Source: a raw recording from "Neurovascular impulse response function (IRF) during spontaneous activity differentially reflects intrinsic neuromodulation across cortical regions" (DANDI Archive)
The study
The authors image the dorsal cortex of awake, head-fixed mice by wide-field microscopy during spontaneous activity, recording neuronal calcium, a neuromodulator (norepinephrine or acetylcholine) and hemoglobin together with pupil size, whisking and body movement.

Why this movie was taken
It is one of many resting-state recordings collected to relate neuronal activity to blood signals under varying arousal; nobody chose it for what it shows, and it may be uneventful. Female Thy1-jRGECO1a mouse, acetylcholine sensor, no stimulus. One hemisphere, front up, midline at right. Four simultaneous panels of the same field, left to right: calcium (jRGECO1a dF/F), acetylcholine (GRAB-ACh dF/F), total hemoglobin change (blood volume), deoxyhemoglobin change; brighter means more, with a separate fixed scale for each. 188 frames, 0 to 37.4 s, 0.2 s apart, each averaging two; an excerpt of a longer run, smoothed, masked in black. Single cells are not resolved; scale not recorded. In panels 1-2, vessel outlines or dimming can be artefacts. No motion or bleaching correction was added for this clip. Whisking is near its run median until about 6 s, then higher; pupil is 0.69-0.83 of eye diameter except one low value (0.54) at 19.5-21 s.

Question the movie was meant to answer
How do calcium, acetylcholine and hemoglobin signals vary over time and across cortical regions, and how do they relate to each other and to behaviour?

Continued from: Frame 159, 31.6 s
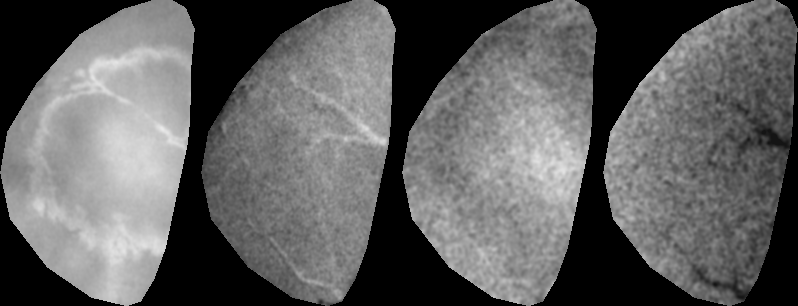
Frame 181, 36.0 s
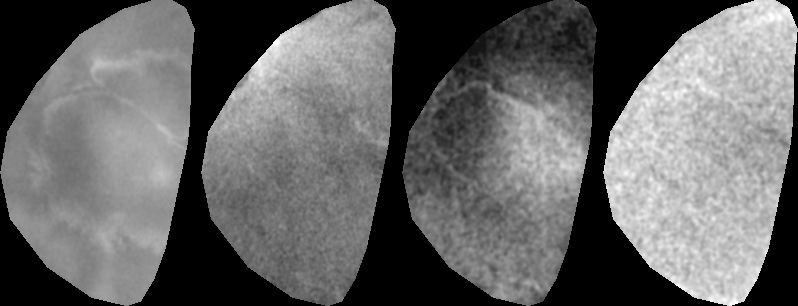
The cortex fires its broadest bout for several seconds, draws a large oxygen-rich inflow, then abruptly quiets. Summed calcium surges posteriorly by 32.0 s, spreads frontocentrally by 32.4 s, when the hemisphere is at its most active, then flares medially and posteriorly at 33.0 s. Blood volume peaks medially and posteriorly at 33.6 to 34.0 s, again about 1 s later. The posterolateral artery fills too, but paired bright and dark edges along frontolateral vessels appear at 32.0 s and last to about 35 s, so a small brain shift makes thin-vessel detail less reliable here. Deoxyhemoglobin bottoms at 34.8 s, deepest medially and in midline-converging veins. A lateral patch stays quieter in calcium and poor in blood, while medial cortex remains active and well filled to 35.2 s, so supply partly follows regional activity.

GRAB-ACh peaks frontomedially at 32.4 s and falls before the main inflow, so release has probably waned, with absorption deepening the drop. It recovers from 34.4 s while blood volume is still high, suggesting renewed release, and peaks at 35.6 s.

Deoxyhemoglobin climbs from 35.0 s, before calcium falls after 35.4 s, and is high everywhere by 36.0 s, its fastest rise of the clip. The quiet spell therefore did not start this loss; constriction or a pressure change is more likely.

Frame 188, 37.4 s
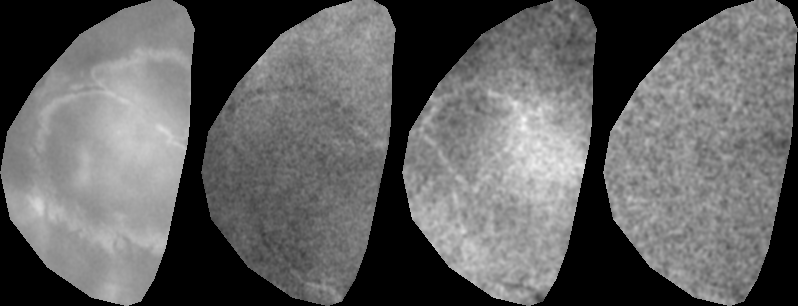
The cortex recovers quickly from its brief quiet spell, and oxygenated blood returns as acetylcholine falls. Summed calcium bottoms at 36.2 s, reappears in a posterolateral focus at 36.4 s, then rises broadly, strongest in medial-central and posterolateral cortex by 37.4 s. Blood volume is climbing and should dim fluorescence, so the recovery is probably neuronal.

Blood volume rises and deoxyhemoglobin starts falling by 36.4 s, before the broad calcium recovery. That recovery therefore cannot have triggered the inflow; relaxing constriction or a passing pressure change is more likely, and any response to it would come after the clip ends.

GRAB-ACh falls from 35.8 s, before frontal blood volume recovers, so release probably waned. Its slight frontomedial rebound from 37.0 s, as the cortex refills, may be renewed release but is small.

The anteromedial vein stays above its surroundings in deoxyhemoglobin and dark in GRAB-ACh to about 37.0 s, as expected until oxygen-rich blood fills it. The calcium arc dims and brightens with overall calcium and extends well beyond this vein, so the vein cannot account for it.

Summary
Cortical neurons fire spontaneous bouts, vessels supply oxygenated blood, and basal forebrain axons supply acetylcholine. In this awake mouse, summed calcium climbs through the clip, from about 3% below baseline to 9% above it at 32.4 s, as the pupil tends to widen, with regional bouts on top. Acetylcholine climbs soon after whisking increases (7.0 to 9.0 s), then waxes and wanes repeatedly, often strongest frontomedially.

Blood volume rises about 1 s after calcium where a region is more active than the rest: medially after bouts at 11.8 to 12.6, 26.6 to 27.2 and 28.2 to 29.4 s, posterolaterally after the posterior bout at 24.2 to 25.0 s, and medially and posteriorly after 32.4 to 33.0 s. Larger, hemisphere-wide swings of blood volume run underneath, with deoxyhemoglobin falling about 0.6 s after volume rises. Veins swing with the tissue, only further. Near 19.4 and 36.0 s oxygenated blood is lost quickly. At the end it returns before calcium recovers broadly.

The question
The movie answers partly. Calcium varies most between regions. Once the hemisphere average is removed, local blood volume follows local calcium by about 1.0 s across most of the cortex (typical correlation 0.45, chance about 0.1), and five other recordings give 1.0 to 1.2 s. The hemisphere average of blood volume does not follow average calcium (at most 0.15, within chance), and inflow precedes the calcium rise near 5.2, 19.8 and 36.4 s, so the wide swings need another drive.

Acetylcholine varies with calcium almost without delay (correlation about 0.6, above chance), through shared arousal, with some crosstalk possible. It runs opposite to blood volume (correlation -0.78, volume lowest about 0.2 s after an acetylcholine peak). Calcium is higher when the pupil is wider, but both drift upward in one short clip, and behaviour is known only in 1.5 s averages. One mouse and one clip cannot establish cause. A jagged arc in the calcium signal is fixed in shape in two recordings of this mouse and scales with calcium; it is neither spreading activity nor simply a vein.

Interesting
1. Blood volume, deoxyhemoglobin and GRAB-ACh share a rhythm of about 4 s (0.25 Hz) that is not the main rhythm of calcium: volume peaks near 18.4, 22.0, 25.8, 30.4 and 33.6 s, GRAB-ACh near 15.8, 19.6, 23.6 to 24.4, 26.8, 32.4 and 35.6 s. The opposition recurs in another recording of this mouse, but in three other mice the two signals vary mainly together. It could be a slow arousal rhythm that constricts vessels, vasomotion with residual absorption, or both. I am fairly sure of the rhythm, unsure of its cause. Test: full-run coherence, an acetylcholine-insensitive sensor, and cholinergic and adrenergic blockade.

2. Oxygenated blood is lost abruptly near 19 and 35 to 36 s and returns before calcium recovers. Near 19 s a posterolateral artery is darker than its surroundings and vessel outlines do not shift, which favours constriction; a brain shift does affect 32 to 35 s. I have moderate confidence in a vascular cause at 19 s and less at 36 s. Test: record blood pressure and respiration, and image arteriole diameter.

3. Local coupling of about 1 s survives on top of vascular swings that ignore calcium. I am fairly confident of both, less of what separates them. Test: compare local and hemisphere-wide coupling over whole runs, with noradrenergic and cholinergic signals as predictors.

